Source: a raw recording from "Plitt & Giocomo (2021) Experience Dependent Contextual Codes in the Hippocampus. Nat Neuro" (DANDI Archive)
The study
Head-fixed mice run virtual linear tracks whose appearance can be blended between two extremes (morph 0 and 1) while hippocampal CA1 is imaged. It asks how prior experience shapes the way CA1 represents position and context.

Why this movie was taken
It is one of many sessions, not chosen for its content. Awake male mouse R1 (CaMKII-cre) is in the rare morph group, trained largely on the extremes. Two-photon imaging of the CA1 pyramidal layer; GCaMP6f in excitatory neurons brightens as calcium rises with firing. Left: fluorescence. Right: rise above each pixel's clip median, divided by local noise; active cells are bright spots, fine speckle is noise. The clip covers 0-44.95 s in 140 frames, about 0.32 s apart. Laps: 15 (morph 0) ends 1.0 s; 16 (morph 0) 2.8-19.0 s; 17 (morph 1) 20.8-37.0 s; 18 (morph 0.5) from 38.8 s. Rewards: 10.5 and 29.8 s, with the mouse nearly still at about 10-14 and 30-32 s. Licking: 7.8-14.4, 23.6-24.4, 26.6-32.1, 42.4-44.7 s. Five raw frames are averaged per frame, binned 2x2, aligned and smoothed over neighbouring frames, so brief events blur; cells active for much of the clip may be muted at right. Scale not recorded.

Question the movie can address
Which cells brighten, when, and how does this relate to track position, running, reward and track appearance?

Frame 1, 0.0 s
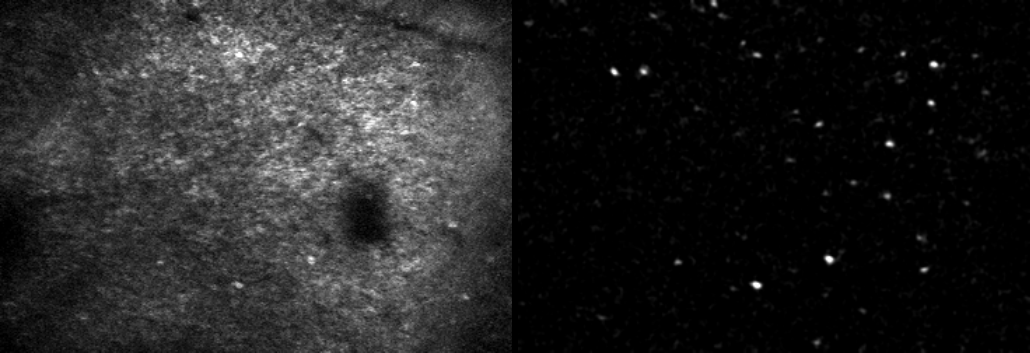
The tissue is the CA1 pyramidal layer of an awake mouse, a sheet of densely packed excitatory neurons whose GCaMP6f brightens when spiking lets calcium into the cell body. The dark oval and the thin dark line are probably blood vessels, which carry no indicator and block light. From other work, many CA1 pyramidal cells are place cells: inputs from CA3 and entorhinal cortex, shaped by local inhibition, drive each to fire in a limited stretch of a track, and a change of context can remap which cells fire where. Neighbouring cells need not share fields. The coming laps, two at morph 0, one at morph 1 and then an intermediate blend, offer a first look at whether the active set follows position, reward, running or track appearance.

Right now the mouse is in the last second of lap 15 at morph 0, and the network is sparsely active. Roughly a dozen cells stand clearly above their own clip median, scattered across the layer with no obvious clustering, while most of the tissue is near baseline. In the close-up one soma is strongly lit and a few others are weaker. These cells may code the track's end, but calcium outlasts spiking, so some may be fading from earlier firing. One moment cannot establish a place field; recurrence at the end of lap 16 would support it.

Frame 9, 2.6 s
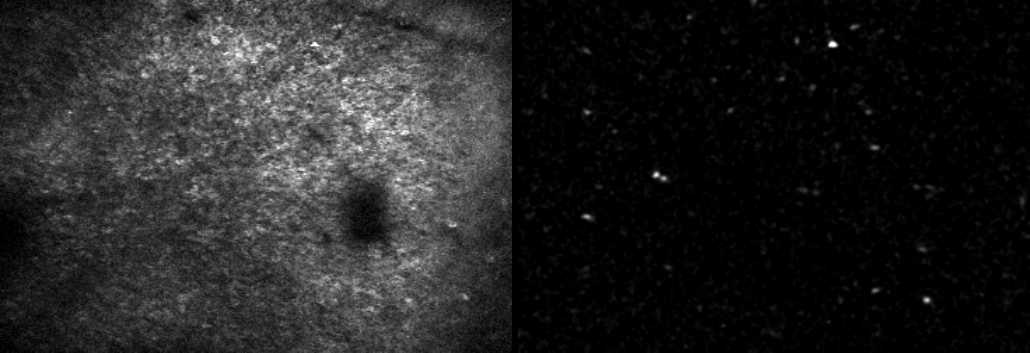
The network swaps its active set as the mouse passes from the end of lap 15 into the gap before lap 16. The lap-end cells do not switch off together: at 0.3 s some are still brightening while others fade. By 1.0 s most have dimmed, though two in the upper left of the layer remain bright, and by 1.3 s almost all are near baseline. Such a fall fits firing that has stopped while calcium is cleared and GCaMP6f releases it. The tissue pattern looks unchanged, so a focus shift is a less likely cause.

After a quiet stretch with only weak or brief signals, different cells light up at 2.3 s: one near the top edge and two close neighbours in the left half, joined by one at lower right. They precede lap 16, so they may represent the gap itself; spontaneous firing is also possible. No reward or licking occurs here, so neither explains the change. Recurrence in the next gaps, after 19.0 and 37.0 s, would be the test.

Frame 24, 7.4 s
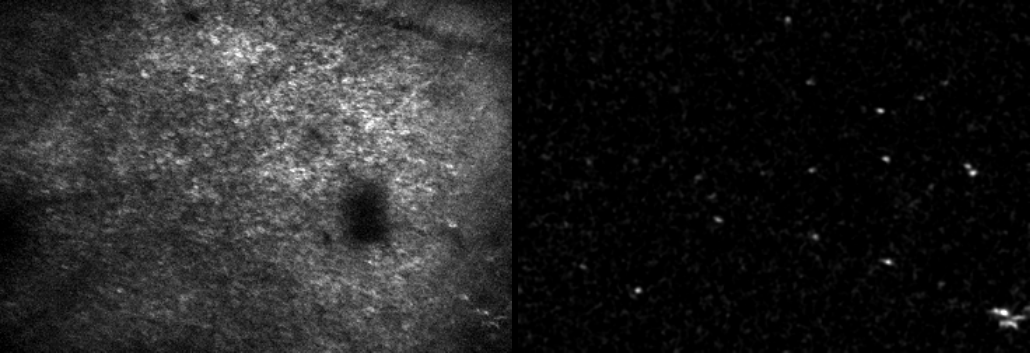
As the mouse runs through the early part of lap 16 (morph 0), CA1 passes activity from one small set of cells to the next, as expected if each place cell fires over its own stretch of track. Most of the gap-time cells are dim by 3.2 s, when three neighbouring cells in the right half brighten; these largely fade by 4.2 s. Two cells at left peak near 5.2 s and are dimmer at 5.8 s, when an upper-left soma lights strongly, then disappears by 6.5 s. Successive cells are scattered across the layer, so track order is not mapped onto the tissue. A sequence on one lap could still follow time or speed.

A soma almost touching the lower-right gap cell flares at 5.8 s, but its centre is consistently displaced, so it is probably a close neighbour. The gap cell itself appears silent here, which leaves a link to the gap or the coming track start possible.

At 7.4 s a branched signal, also visible in raw fluorescence, appears at the lower-right edge. Its shape suggests active dendrites rather than a soma, though tissue movement could contribute. It precedes recorded licking and reward.

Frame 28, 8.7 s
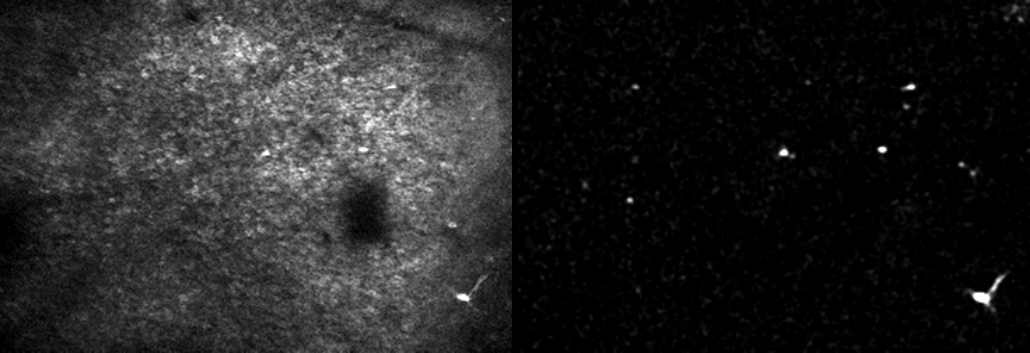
CA1 hands activity to another set of cells as the mouse nears the reward site, and one neuron fires especially strongly. In the lower-right corner, the branched signal fades by 8.1 s; a soma just beside it then lights at 8.4 s and brightens further by 8.7 s, with a process extending from it. Calcium filling both soma and process suggests a burst of spikes invading the dendrites, possibly with a dendritic plateau, though a calcium signal alone cannot show one. The vessels stay put, so movement is unlikely. The earlier branches lie in a different place and probably belong to another cell.

Elsewhere, the close pair near the right edge peaks at 7.8–8.1 s and is dim by 8.7 s, while a cell above the large vessel turns on at 8.1 s and stays bright. Another near the centre joins at 8.7 s.

Licking starts at 7.8 s, before reward, so anticipation, position and speed all remain possible drivers. The pair was already active before licking. Reward itself cannot explain these signals.

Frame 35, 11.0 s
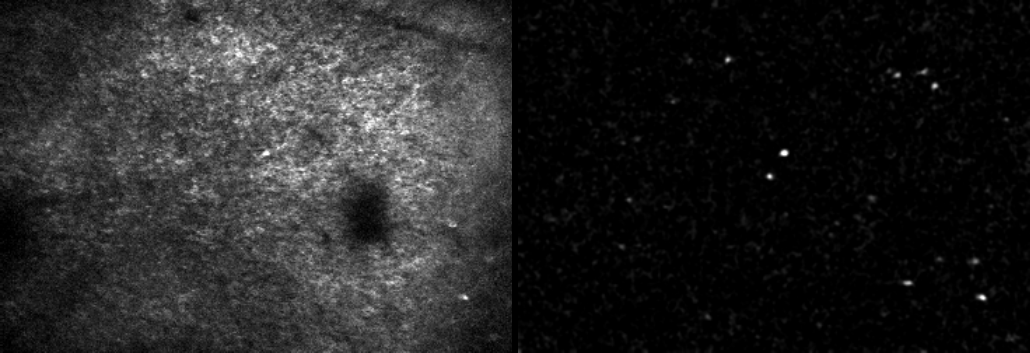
CA1 keeps turning over its active set as the mouse stops and is rewarded at 10.5 s, with no layer-wide surge. The strongly firing corner cell is winding down: its process is nearly dark by 9.4 s, while its soma dims slowly and is still lit at 11.0 s. Thin dendrites probably clear calcium faster because they have more membrane for their volume, so the burst was likely ending by about 9.1 s.

The cell above the vessel also fades by 9.4 s, whereas the central neuron peaks around 9.1–9.7 s and declines gradually. Two upper-right cells, lit by 9.4 and 10.3 s, and a left-side cell, strong at 10.3 s, brighten before reward, so approach, slowing or licking fit better than reward delivery.

A lower-right cell appears at 10.7 s and strengthens by 11.0 s, when one beside the central neuron and one near the upper edge also light. These three could reflect reward, consumption or immobility, which coincide here. The stop on lap 17 tests whether they recur.

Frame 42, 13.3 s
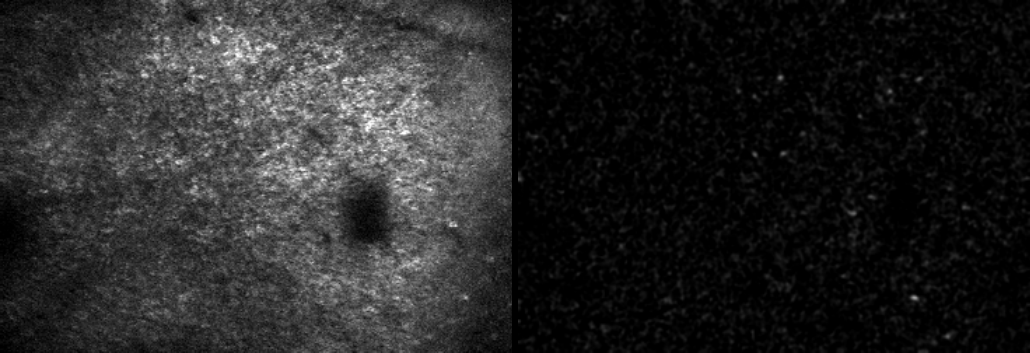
CA1 falls nearly silent while the mouse stays almost still and keeps licking. An upper-right cell peaks at 11.3 s, after reward, but the central neuron and most others are already dimming. By 12.3 s only faint traces remain, and through 13.3 s just a few weak signals appear, mainly at lower right. The tissue and vessels look unchanged, so loss of focus is unlikely.

The three cells that lit around reward also fade by about 12.3 s. Licking and immobility outlast them, so neither alone sustains their firing. A transient response to reward or stopping fits better, as does a brief spontaneous event.

In other work, stopping takes CA1 out of its running-related theta state, place-cell firing drops, and short sharp-wave ripples appear. Such a shift probably contributes here, but electrical rhythms are not recorded, and sparse ripple spikes could be blurred away. If so, renewed running after about 14 s should restart the sequence.

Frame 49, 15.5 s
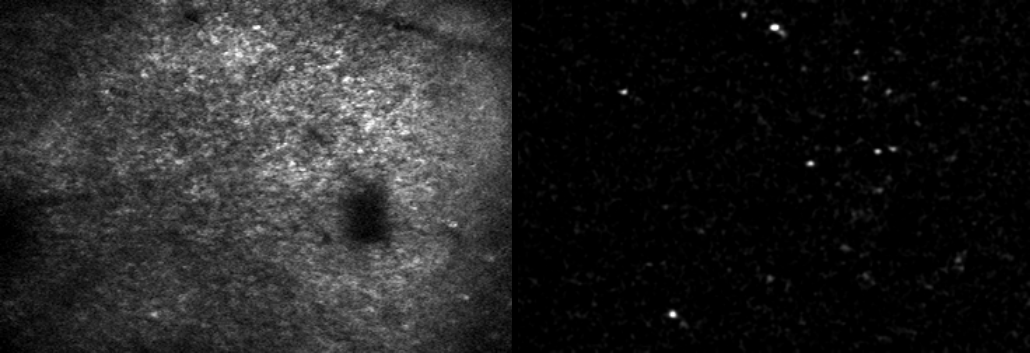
CA1 restarts its sequence as the mouse sets off again, as predicted if loss of running had quieted the layer. A cell just left of the large vessel leads, strengthening from a faint trace by 13.6 s. A cell above that vessel and one farther right follow by 13.9 s. Turnover then quickens: the far-right cell is dim by 14.9 s, when a cell near the top edge, one at left and two at right are bright. By 15.5 s the first two have faded, and a lower-left cell and several near the centre have taken over, while the top-edge cell stays strong.

The earliest cells brighten when the mouse has barely moved, so a new position alone does not easily explain them. The far-right cell appears to be one that fired at 10.0–11.3 s, and the mouse is still near 273 cm. A place field here, silenced by stopping and released as running resumes, would explain both events. Movement onset, with returning theta and place-cell drive, is therefore probable, though smoothing blurs these onsets. Licking continues until 14.4 s, so its end cannot have triggered them. Later cells could follow position, speed or time since departure.

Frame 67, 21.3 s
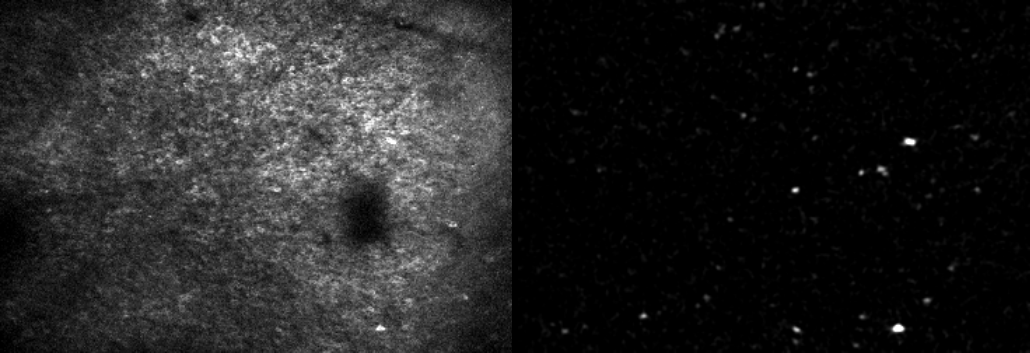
CA1 fires its lap-end set again, quietens between laps, then recruits a new set as the morph 1 track begins. At 16.5 s, two close cells near the centre and a signal at the lower-right edge are bright. These have dimmed by 17.5 s, when a lower-centre soma fires strongly; it fades from 18.4 s. From 17.8 to 18.8 s, at about 400–440 cm, at least five of the nine brightest cells from the end of lap 15 light again in the same places. Both laps are morph 0, so this recurrence supports place fields near the track's end, though speed is also similar.

After the lap ends at 19.0 s, only one left-side cell is strong at 19.4 s. The mouse keeps running at about 60 cm/s, so stopping does not explain the quiet; loss of track cues may reduce place-cell drive. By 20.4 s the top-edge and lower-right cells from the first gap fire again, after one of the left-half pair returns weakly at 20.1 s. They again precede the track's start, so they probably represent the gap or the approach to a new lap.

Half a second into lap 17, strong cells light at right and near the lower edge, with weaker ones between centre and right. Most cells that opened lap 16 stay dark at a similar position and speed, as expected if CA1 remaps between the two tracks, though this is one lap of each.

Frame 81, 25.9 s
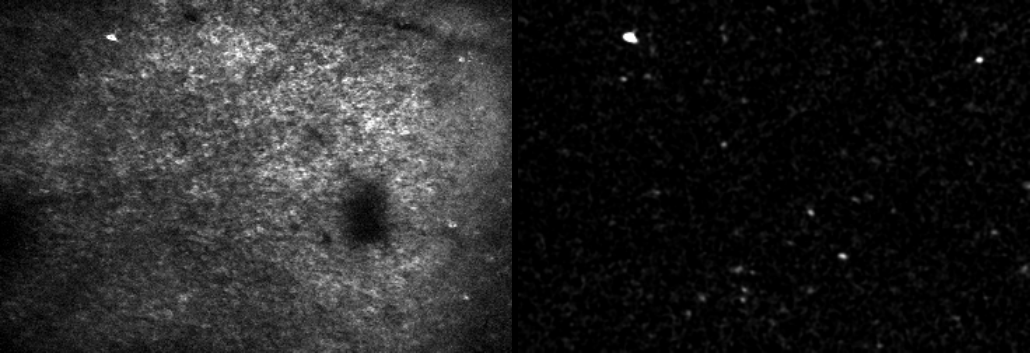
CA1 continues handing activity between scattered cells as the mouse runs through lap 17, so turnover is not special to morph 0, but the cells taking part are different. The strong right-hand cell seen at track start is faint by 22.0 s, when several weaker cells are lit. The bright lower-edge cell is dark by 23.0 s, leaving a weaker signal just below it, probably a neighbour.

Just right of the large vessel, a close pair lights at 23.6 s; one fades while the other outlasts it. Brief licking at 23.6–24.4 s brings no broad recruitment. Instead, more cells are bright at 25.2 s, after licking stops. By 25.9 s most have dimmed and an upper-left soma fires strongly enough to stand out in raw fluorescence, suggesting a spike burst. It lies well apart from the upper-left soma that fired on lap 16.

Over the first 200 cm, almost none of the strong lap 17 cells fired at the matching position on lap 16. In other work, CA1 remaps globally between virtual tracks, so that one sequence does not predict the other (PMC13092332). That fits here, although the mouse also slowed earlier on this lap and there is only one lap of each.

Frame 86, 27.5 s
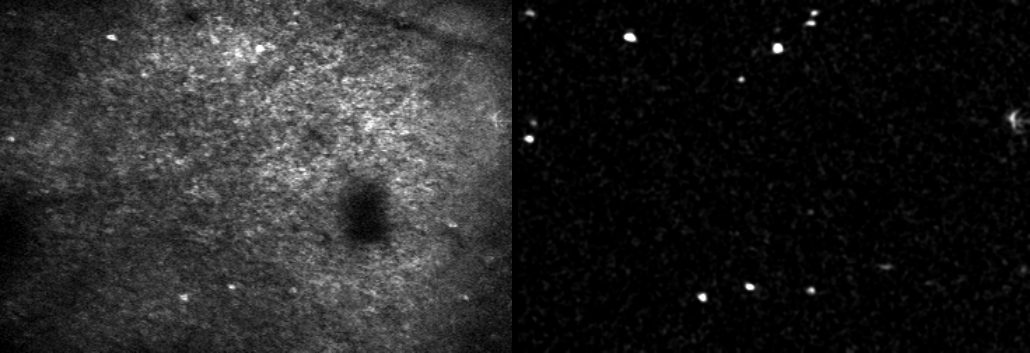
CA1 recruits a larger set of cells as the mouse nears the lap 17 reward, while the upper-left neuron stays active for over 1.5 s. GCaMP6f usually decays faster than that, so this soma probably kept spiking rather than firing one brief burst; it begins to dim by 27.5 s. A thin signal beside it peaks at 26.5 s and is gone by 27.2 s, perhaps a dendrite clearing calcium quickly, though no link to the soma is visible.

Handovers continue: a cell left of the large vessel and an upper-centre cell, bright at 26.5–26.8 s, fade as the latter's neighbour strengthens. By 27.5 s cells near the top and left edges and in the lower half are also lit, and a branched, probably dendritic signal has grown at the right edge.

Most of this broadening follows licking onset at 26.6 s but precedes reward. Anticipation is possible, yet the brief earlier licking recruited few cells, so approach position or slowing may matter more.

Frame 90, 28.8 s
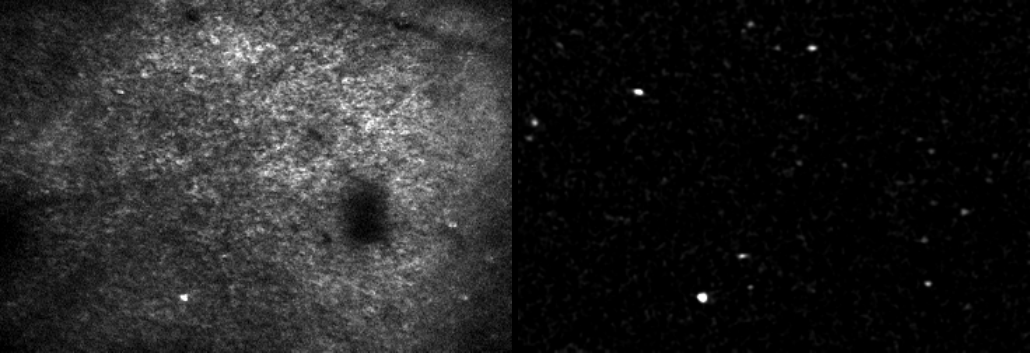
CA1 drops most of the cells it recruited on approach about a second before the lap 17 reward, leaving two strongly active. The upper-left neuron's long event is over by 28.1 s, and the branched signal at the right edge peaks near 27.8 s and is gone by 28.5 s. The upper-centre cell, the left-edge pair and two of the three lower cells then fade.

Handover continues on a smaller scale: a different upper-left cell starts by 28.1 s and stays bright, while an upper-right cell joins at 28.8 s. The lower-left cell stays strong for over 1.3 s and is brightest in raw fluorescence at 28.8 s, so it is probably still spiking.

Licking continues throughout, so it does not by itself sustain the larger set; cells leaving their fields, or slowing before the stop, may explain the decline. On lap 16 the strongest quieting came after reward, so reward is not needed for at least partial thinning.

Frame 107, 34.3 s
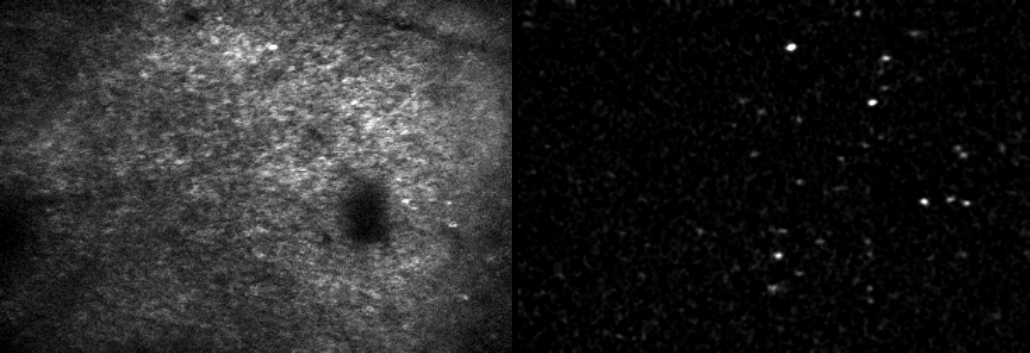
CA1 repeats the rhythm of lap 16 on morph 1, but with other cells: it thins almost to silence during the rewarded stop, then rebuilds once running resumes. An upper-centre cell brightens at 29.1 s and is already strong at 29.4 s, before reward at 29.8 s, so delivery did not start it; the lower-left cell also remains lit. Both are dark by 30.7 s, when one cell near the upper-right edge is strong and another below the vessel is weaker. Neither lies where a cell lit around the lap 16 reward, and none of those earlier cells returns. A shared reward or stop response is therefore not evident; these two could reflect this track's reward site, stopping or brief spontaneous firing.

Only isolated cells are lit at 31.7 and 32.3 s. By 33.3 s several scattered cells have turned on, largely replaced by 34.3 s. Recovery after both stops favours running-related theta drive as the gate on activity, whichever track is shown, although here licking ends as movement returns.

The upper-centre cell fires again at 32.0–33.6 s, as the mouse leaves the same stretch near 270 cm. One field straddling the stop, silenced by immobility, could explain both events. A cell right of the vessel lit at 32.3 and 34.3 s is harder to fit to one traversal.

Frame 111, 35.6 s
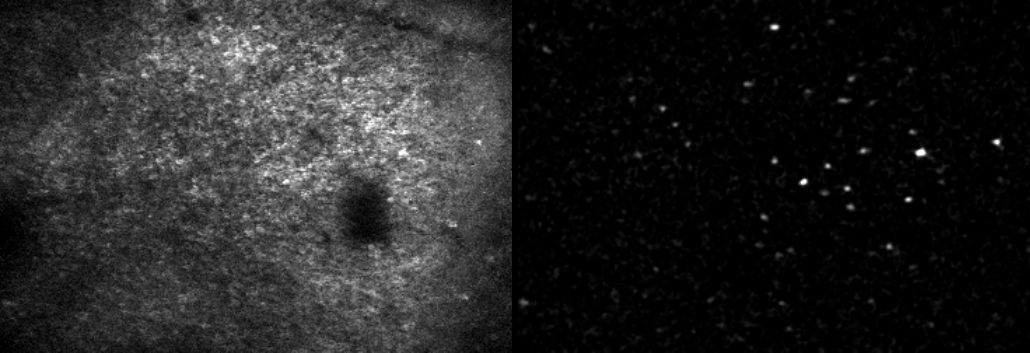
CA1 replaces its active set as the mouse runs toward the end of lap 17, and the new set is broader, with more than a dozen mostly weak cells. The upper-centre neuron and two cells on the right are fading by 34.6 s. A lower-centre soma peaks around 34.6–34.9 s and is gone by 35.6 s, overlapping with its successors rather than handing over sharply. A close pair above and left of the vessel is lit by 34.9 s: one dims while the other strengthens. Above and right of the vessel, a soma rises from faint at 35.2 s to strong at 35.6 s, bright enough to stand out in raw fluorescence, so it probably fired a burst.

No licking or reward occurs here, so overlapping place fields fit this turnover, though time and speed still covary. A lower-centre soma also fired after the lap 16 stop, but it lies clearly apart from this one and fired farther along the track, so it is a different neuron and gives no evidence of a field kept across morphs.

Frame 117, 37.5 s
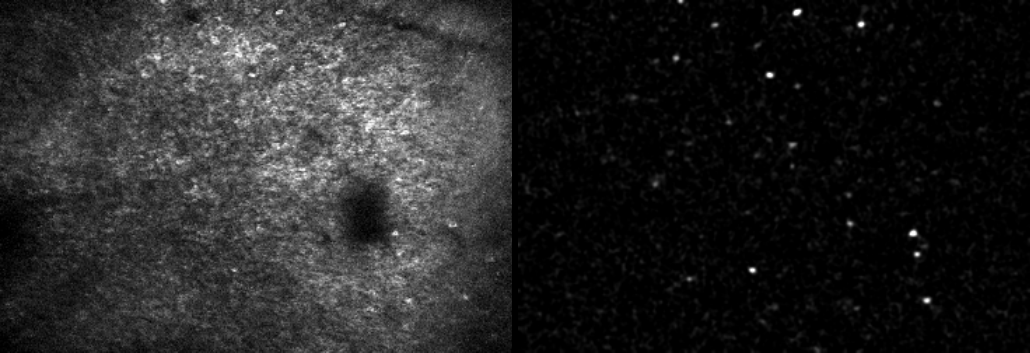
CA1 runs through its final lap 17 set and keeps recruiting cells past the track's end. The soma above and right of the vessel fades from 36.2 s and is nearly dark by 36.5 s, while a neighbour above the vessel peaks around 36.2 s and then declines. An upper-left neuron rises from 35.9 s, stands out in raw fluorescence at 36.2–36.5 s, and is gone by 37.5 s, consistent with a short spike burst. The cells that marked the ends of both morph 0 laps stay dark over the same final stretch, so these neurons appear to fire for place and track appearance together.

By 36.9 s, just before the lap ends, two top-edge cells and a lower-centre cell light up, and they stay bright into the gap. After the end, cells right of and below the vessel strengthen, and an upper-centre cell appears by 37.5 s as its neighbour fades. Smoothing and slow calcium clearance could carry over older signals, but these rises suggest fresh firing, so track loss does not silence the layer at once, weakening my cue-loss idea. The lower-right cell seen in both earlier gaps fires again at 37.5 s, earlier in this gap than before.

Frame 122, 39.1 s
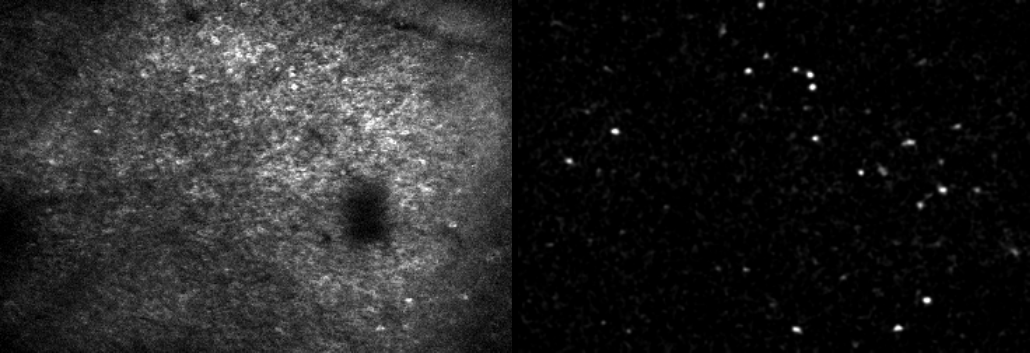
CA1 falls back briefly in the gap, then recruits a broad set as the morph 0.5 track begins, and much of that set is the one that opened the morph 1 lap. Both top-edge cells and the lower-centre cell dim by 37.8 s, so their activity past the lap end was short. The two cells beside and below the vessel fade by 38.2 s, when an upper-centre soma lights, as it did just before lap 17. It stays bright through 38.8 s and stands out in raw fluorescence, probably a spike burst.

The lower-right gap cell dims by 38.2 s, then flares again from 38.5 s, so it has now fired just before all three track starts, whatever the morph. A branched, probably dendritic signal at the right edge peaks around 38.5–38.8 s. A weak left-half pair at 38.2–38.5 s is not the pair of the first gap, and that gap's top-edge cell stays dark, so gap activity recurs only in part.

By 39.1 s, more than a dozen cells are lit. At least six of the brightest also fired around the start of lap 17, and almost none at the start of lap 16. The new track's onset could drive this, but some were rising at 38.8 s and smoothing blurs that order.

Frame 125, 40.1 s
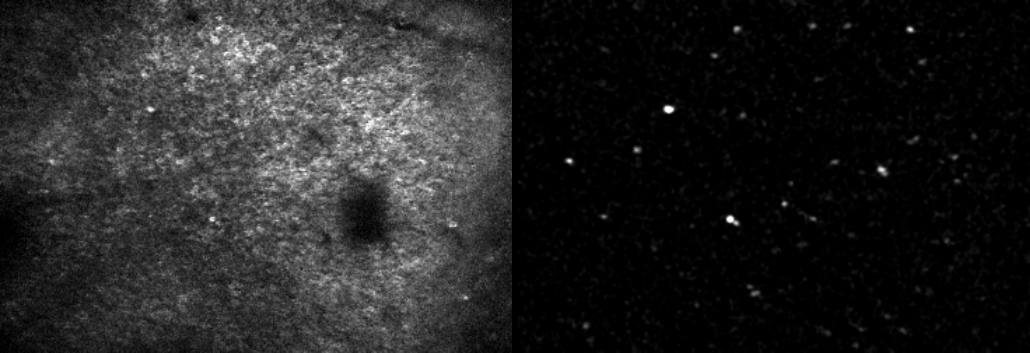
CA1 narrows the broad set recruited at the start of the morph 0.5 track and follows the morph 1 sequence through a few strongly firing cells. The upper-centre cluster and lower-right cell, bright at 39.1 s, fade sharply by 39.5 s and are almost gone by 39.8 s. Meanwhile a left-edge cell and one just above the large vessel strengthen, then dim by 40.1 s. An upper-left soma and one left of centre take over: the latter rises from faint at 39.5 s to strong by 39.8 s, and both stand out in raw fluorescence at 40.1 s, probably reflecting spike bursts.

The cell above the vessel, the upper-left soma and, more weakly, the one left of centre fired within about 20 cm of these positions on lap 17. The lap 16 set hardly overlaps. The blend therefore seems to recruit much of the morph 1 map here, as expected if an ambiguous scene is completed toward one stored map. Simple carry-over from the preceding lap is less likely, because consecutive laps 16 and 17 shared almost nothing. The match is not complete: the left-edge cell was silent on lap 17 and fired farther along the track on lap 16.

Time since lap start and speed also match lap 17, so position is not isolated. The staggered rises argue against one shared response to track onset.

